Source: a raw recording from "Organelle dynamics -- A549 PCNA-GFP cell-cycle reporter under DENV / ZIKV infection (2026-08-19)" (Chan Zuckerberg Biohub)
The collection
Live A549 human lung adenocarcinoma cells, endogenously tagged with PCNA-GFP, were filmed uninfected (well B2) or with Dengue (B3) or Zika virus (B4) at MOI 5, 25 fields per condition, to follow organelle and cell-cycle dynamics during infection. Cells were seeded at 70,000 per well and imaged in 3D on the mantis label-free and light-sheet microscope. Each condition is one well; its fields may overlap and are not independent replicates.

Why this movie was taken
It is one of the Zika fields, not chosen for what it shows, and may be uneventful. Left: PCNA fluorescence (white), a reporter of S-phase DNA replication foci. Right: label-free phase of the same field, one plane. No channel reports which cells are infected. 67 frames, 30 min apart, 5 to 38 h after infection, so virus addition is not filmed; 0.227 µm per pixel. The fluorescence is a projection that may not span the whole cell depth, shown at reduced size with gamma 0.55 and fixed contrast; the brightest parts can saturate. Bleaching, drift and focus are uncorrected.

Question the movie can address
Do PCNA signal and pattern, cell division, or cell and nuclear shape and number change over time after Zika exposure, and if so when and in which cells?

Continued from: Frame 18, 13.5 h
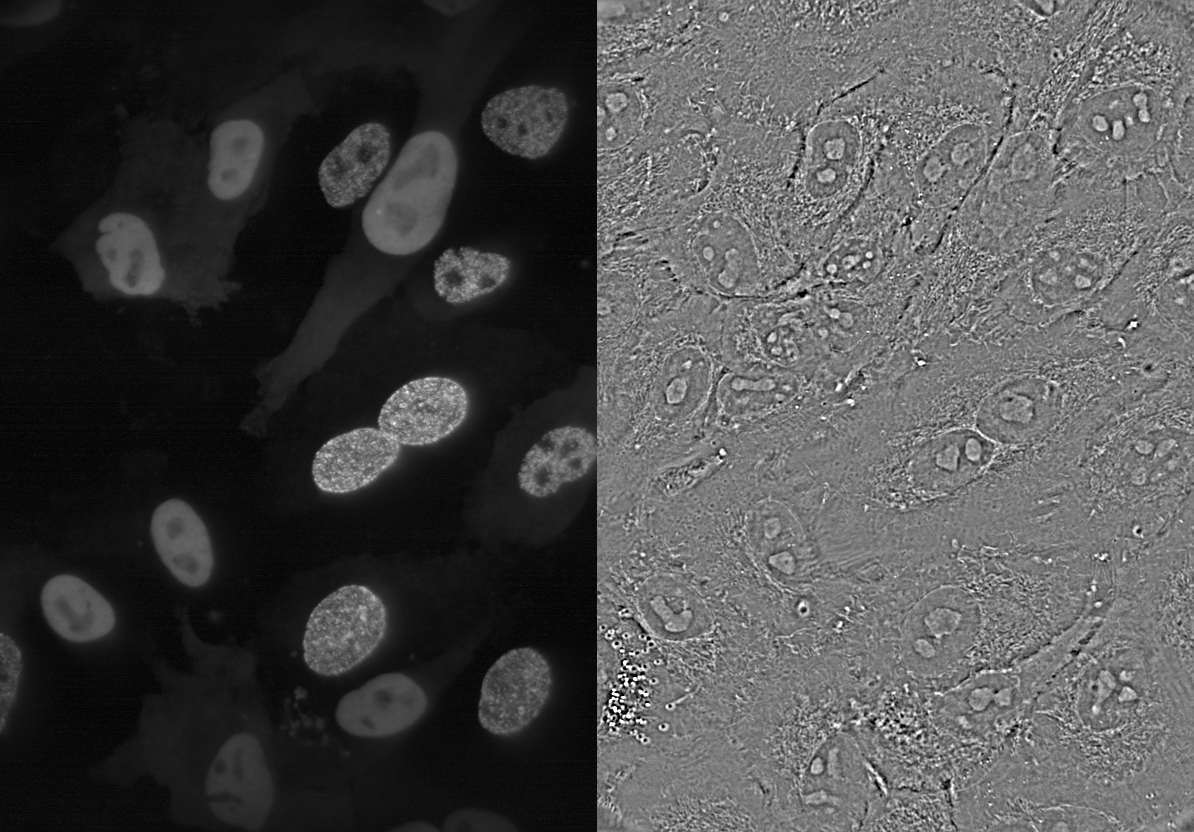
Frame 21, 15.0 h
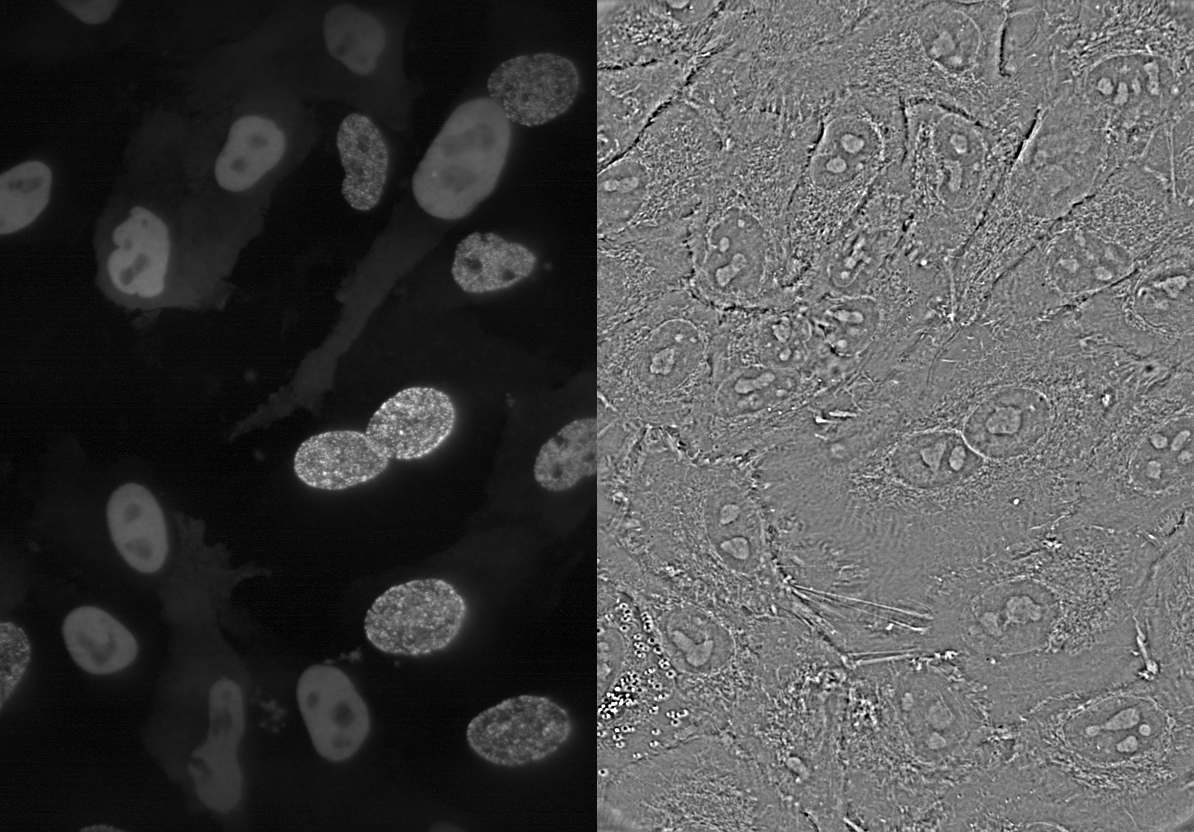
The binucleate cell's S phase moves further toward its late program. Its nuclei, now about 8.5 hours in, still replicate in step, and by 15.0 h a beaded line of PCNA foci traces much of each nuclear rim, with bright clusters inside. The replicating nucleus below them gains a similar rim from 14.5 h, so the shift is not peculiar to the binucleate cell. In other mammalian cells this pattern marks replication of chromatin near the nuclear lamina. The probable sisters on the right also keep their foci, about 2.5 hours into S.

The third mitosis's daughter stretches toward its neighbour, and its nucleus narrows steadily until it is pinched at mid-length, probably squeezed by the migrating cell's cytoskeleton rather than dividing, since PCNA stays nuclear. Nearby cells pull in their margins, leaving straight fibres at remaining adhesions, so the sheet is rearranging.

No new S entry or mitosis is clear, and nothing shows replication stalling; infection status remains unknown.

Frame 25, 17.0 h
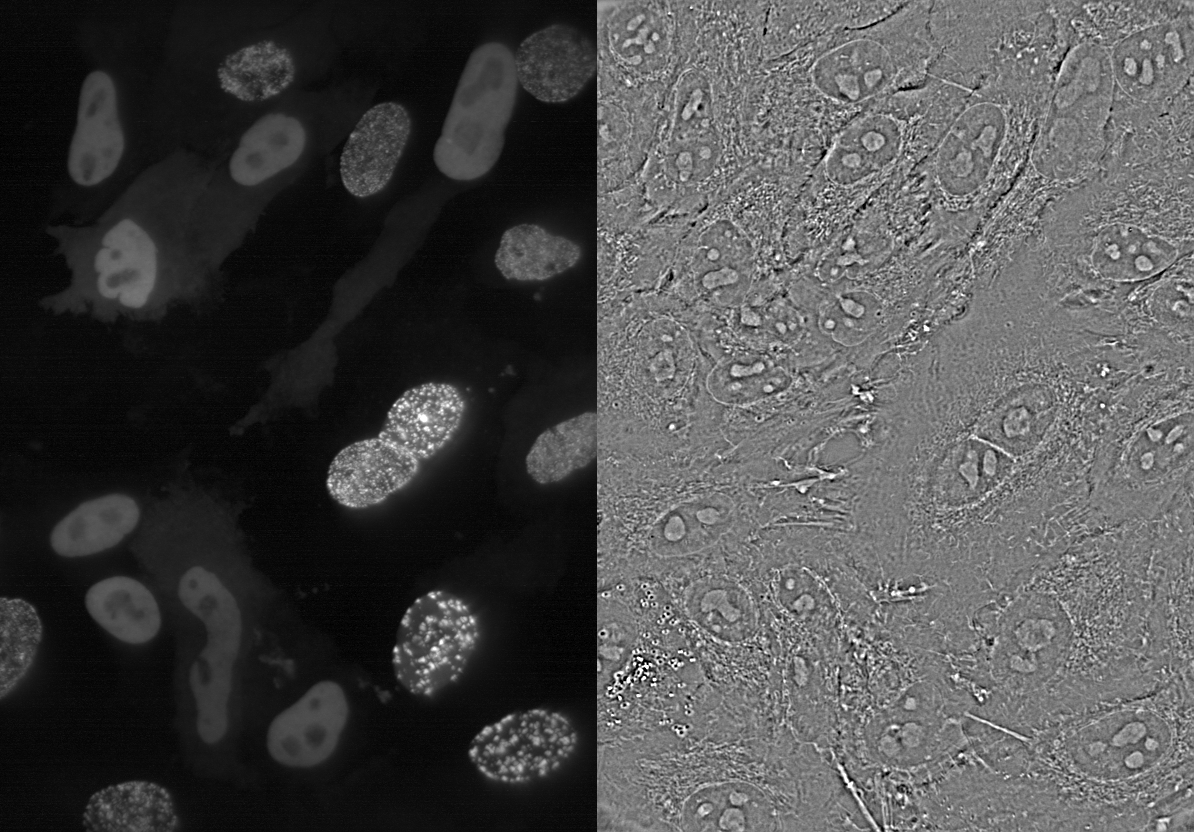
Several cells now carry S phase into its late program, in which fewer, larger replication sites remain. The change is clearest in the single nucleus below the binucleate cell. Its dense fine PCNA foci coarsen by 16.0 h and by 17.0 h have become bright, separate clumps against a darker nucleoplasm. The nucleus at the lower right follows the same course. In other mammalian cells this pattern marks clustered replication of late heterochromatin. Stalled forks could also hold PCNA, but the ordered coarsening favours normal progression; loss of the foci would confirm completion.

The binucleate cell, about 10.5 hours into S, shows a small split: the upper nucleus has larger, brighter foci than its partner. Shared cytoplasm probably sets S entry, while each nucleus partly sets its own pace.

A smooth nucleus near the top enters S, mottled at 16.5 h and full of foci by 17.0 h. The pinched daughter nucleus lengthens into one continuous curved rod, supporting mechanical deformation. No mitosis is seen; infection status remains unknown.

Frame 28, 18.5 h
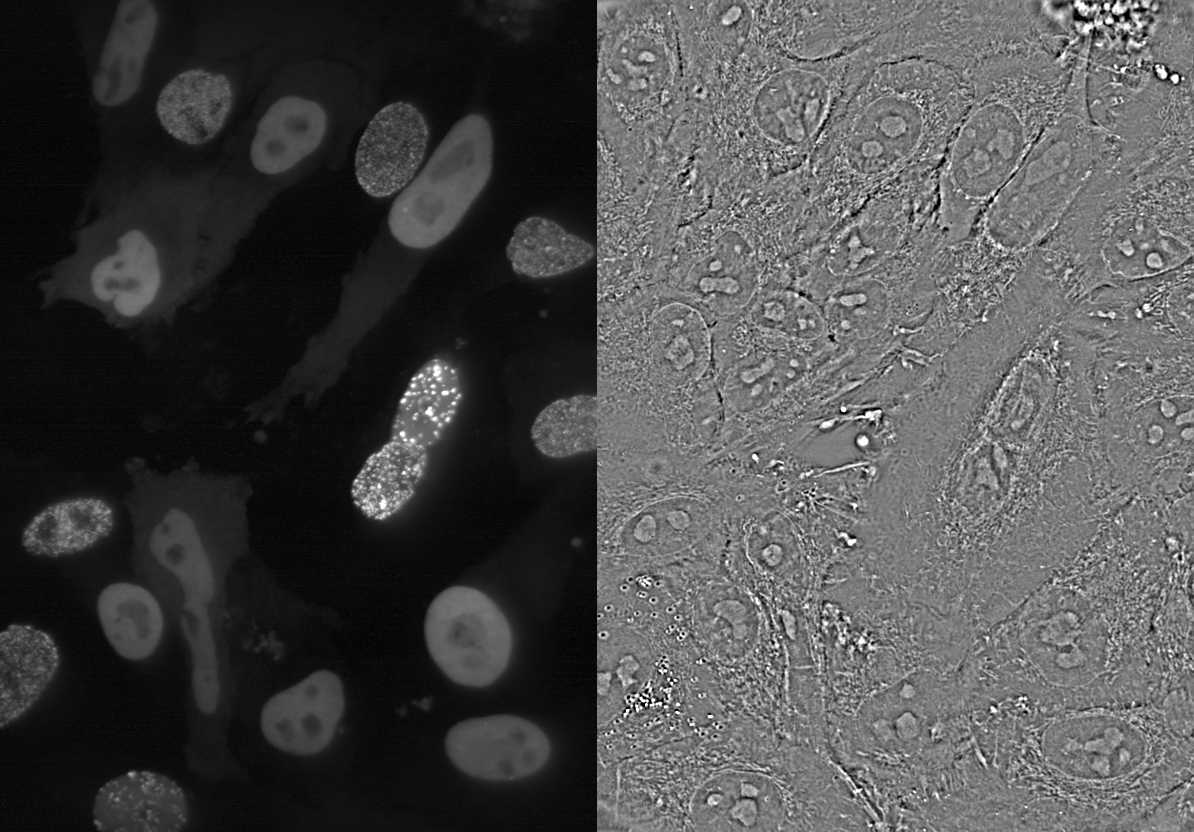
Two cells finish S phase, confirming that their late replication clumps were not stalled. In the nucleus below the binucleate cell, bright PCNA foci fall to a few spots by 17.5 h and are gone by 18.0 h; the lower-right nucleus follows the same course. PCNA returns to a diffuse pool, as expected when clamps unload and G2 begins, so this last step takes under an hour.

The binucleate cell's nuclei drift further out of step about 12 hours into S: the upper one now has large, isolated foci, the lower still denser ones. The upper of two smooth nuclei at left enters S by 18.0 h.

At the upper right, a replicating cell probably dies. Its nucleus has fine foci through 17.5 h, then dims and deforms by 18.0 h as a rounded, blebby mass appears there in phase. By 18.5 h only faint PCNA remains. Virus could contribute, but one death of unknown infection status cannot show it.

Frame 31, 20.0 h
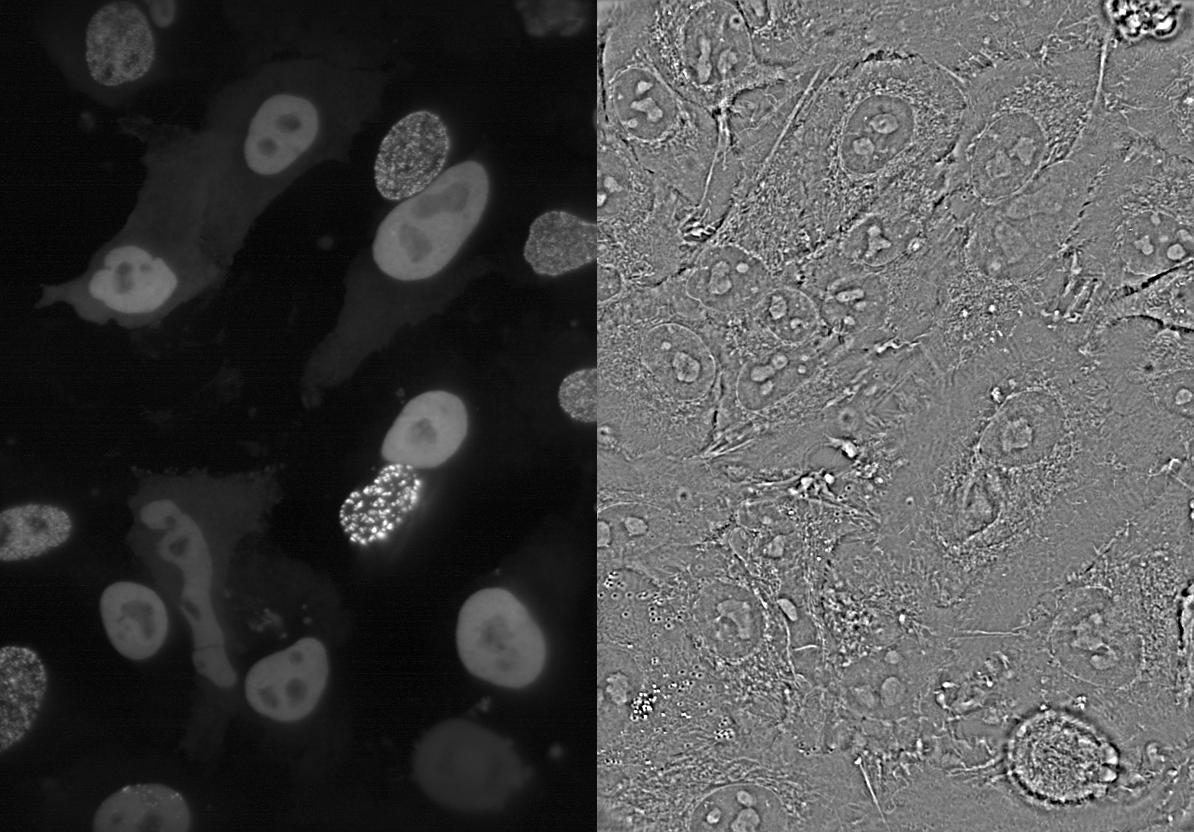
The binucleate cell's nuclei now part ways in the cycle. The upper one keeps only a few PCNA spots at 19.0 h and is smooth by 19.5 h, so its S phase lasted about 13 hours. Its partner still replicates, and its dense foci resolve into larger, separate clumps by 20.0 h. If they share one cytoplasm, completion is decided inside each nucleus. In fused-cell experiments a G2 nucleus waits for a partner in S; a joint mitosis here would support one cell, whereas separate divisions would point to two abutting cells.

The lower-right cell, whose foci vanished around 18.0 h, probably enters mitosis. It draws in its margin at 19.5 h while PCNA stays nuclear, and by 20.0 h it is round with dim PCNA throughout, giving a G2 of roughly 2 hours or less. Daughters are needed to exclude death.

The nucleus at the lower edge also loses most of its foci, nearing the end of S. The rod-shaped nucleus does not recover: it stays drawn out and by 19.5 h a rounded lobe is pinched at its lower end, though PCNA is still held in the nucleus. Its distortion is now sustained, so transient squeezing by neighbours is less likely. Infection status remains unknown.

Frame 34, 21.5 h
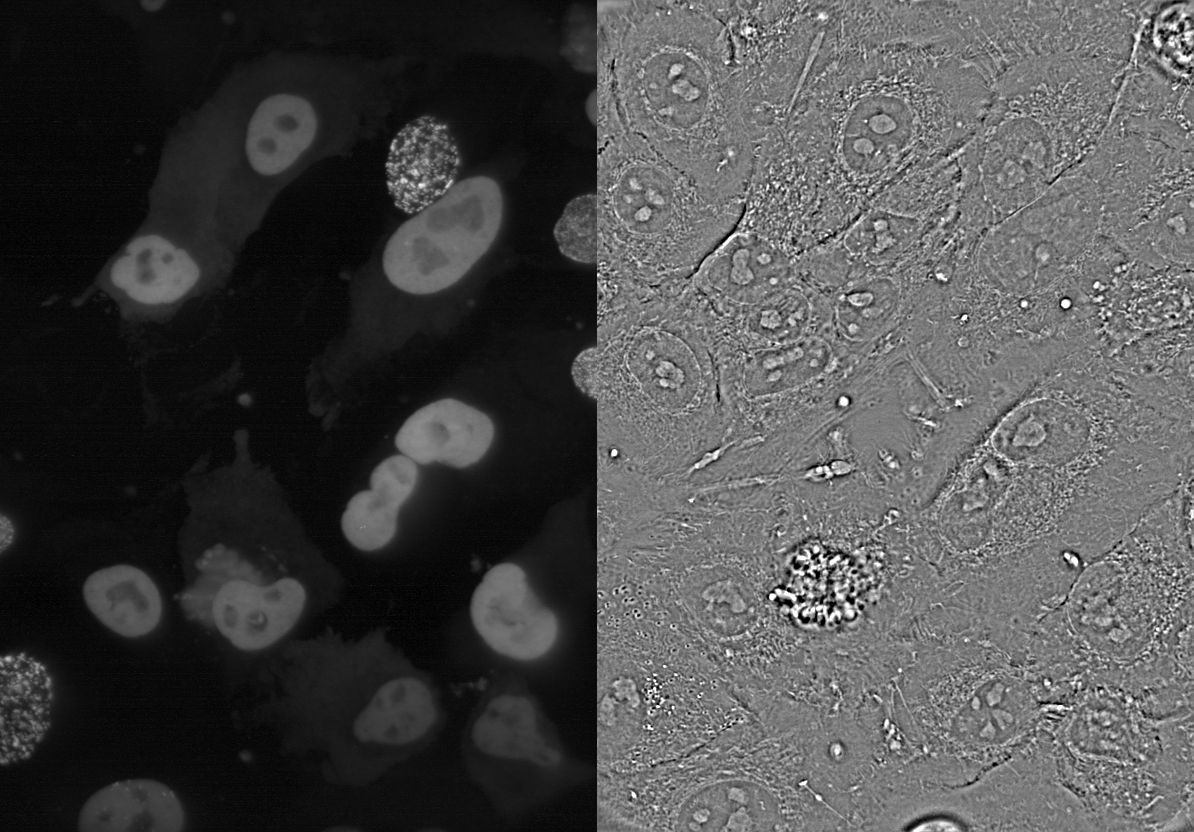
The binucleate cell finishes replicating. Its lower nucleus still has dense PCNA clumps at 20.5 h, scattered spots at 21.0 h and almost none by 21.5 h. It took about 15 hours to complete S, roughly 2 hours longer than its partner, which has stayed smooth and undivided. That fits a G2 nucleus waiting for its partner, though the wait is too short to be proof.

The lower-right cell confirms mitosis over death: two rounded daughters at 20.5 h spread and regain PCNA-filled nuclei by 21.0 h.

The cell with the rod-shaped nucleus probably dies by apoptosis. By 20.5 h it is blebbing throughout, its nuclear outline is lost and PCNA is scattered through it; by 21.0 h it has contracted into a compact mass that does not respread. It showed no S-phase foci since its birth near 11.5 h, so it probably died in G1. Its nucleus had been drawn out for about six hours beforehand, so that distortion may have reflected damage, whether mechanical, mitotic or viral. Infection status remains unknown.

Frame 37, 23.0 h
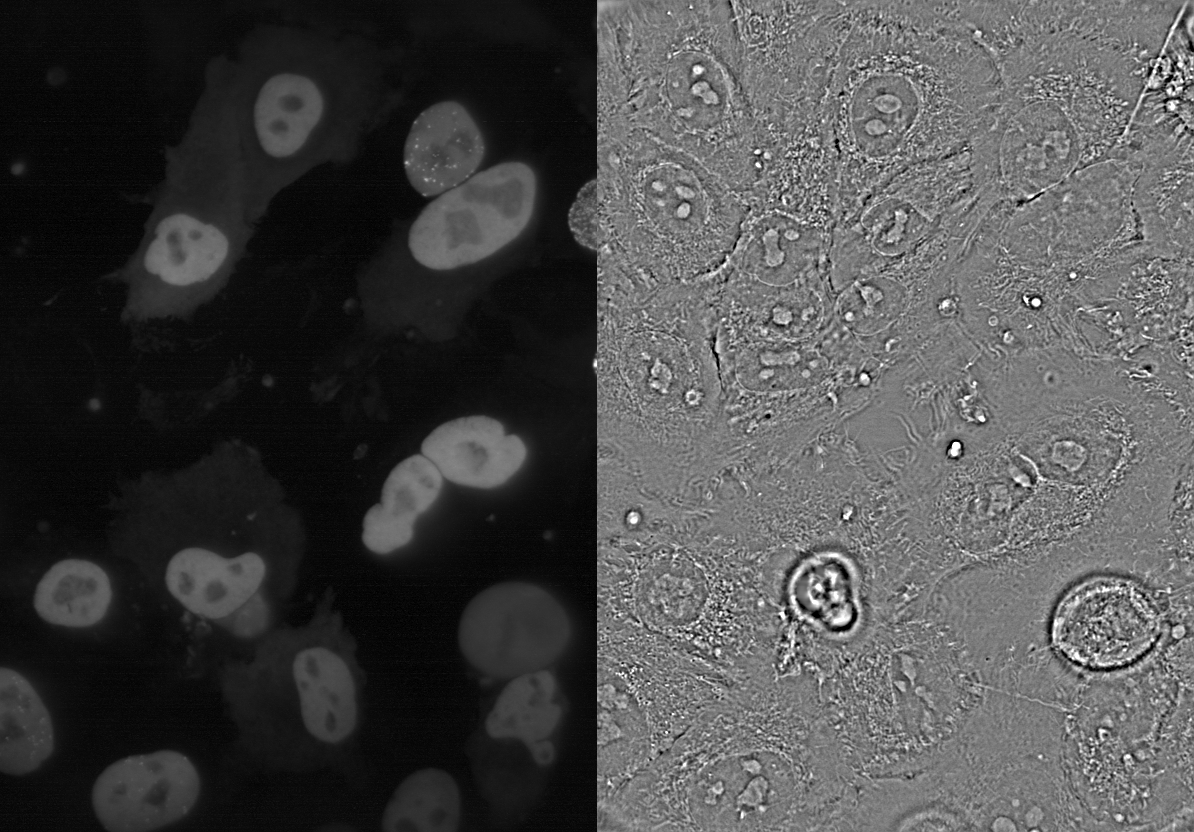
A fifth clear PCNA-bright cell enters mitosis, below the binucleate pair. Its kidney-shaped nucleus keeps its nucleoli through 22.0 h; by 22.5 h PCNA fills the still-angular cell, and by 23.0 h it is round, again showing envelope breakdown before full rounding. If this is the nucleus that lost its foci near 18.0 h, its G2 lasted about 4.5 hours, roughly twice that of the lower-right cell.

Two more nuclei reach the end of S. The left-edge nucleus drops from dense clumps at 22.0 h to a few spots by 22.5 h, and the upper-right one does so between 22.5 and 23.0 h, so terminal clamp unloading is again fast.

The binucleate cell's nuclei stay smooth and undivided, compatible with a shared G2. The dying cell remains a compact body with faint PCNA beside a living neighbour, supporting death. One nucleus at lower right, probably a recent daughter, develops a small bud, perhaps from deformation or missegregated chromatin. Cycling persists at 23 h; infection status remains unknown.

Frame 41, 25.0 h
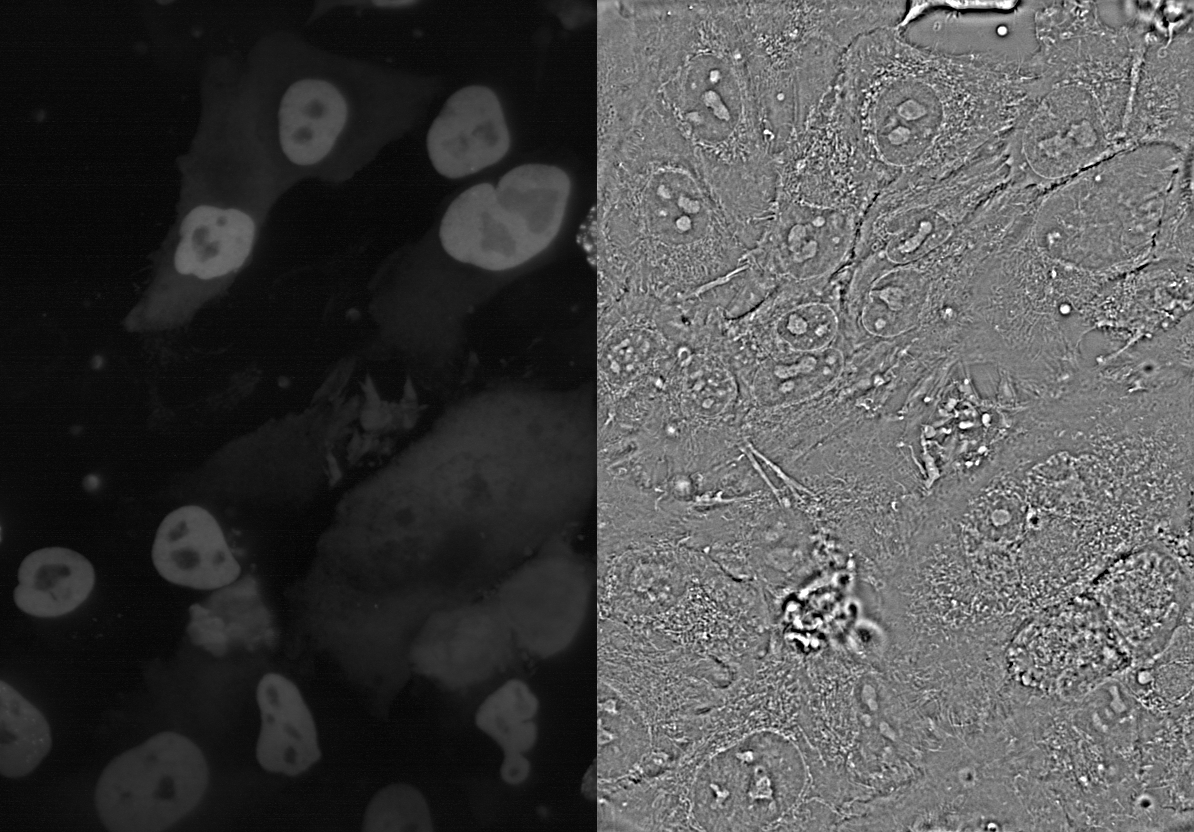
The binucleate cell commits both nuclei to mitosis together. Both hold PCNA through 24.5 h, and by 25.0 h it fills one broad, still-flat cell with no boundary between them. Both envelopes therefore became permeable within the same 30 minutes, strong evidence for one shared cytoplasm. The upper nucleus spent about 5.5 hours in G2 and the lower about 3.5, so the first probably waited for its partner, as in fused-cell experiments. Nucleolar remnants still exclude PCNA, so envelope breakdown precedes full nucleolar dissolution and rounding.

The fifth mitotic cell blebs and cleaves by 24.0 h, and two daughters abut by 25.0 h with PCNA still diffuse. At the left, a PCNA-poor cell goes from granular nucleus to a rounded cell with a chromosome plate at 24.0 h, then two small nuclei with many nucleoli by 25.0 h, directly showing that low reporter signal does not mark arrest.

The dying cell's compact body breaks into irregular debris. Division persists at 25 h; infection status remains unknown.

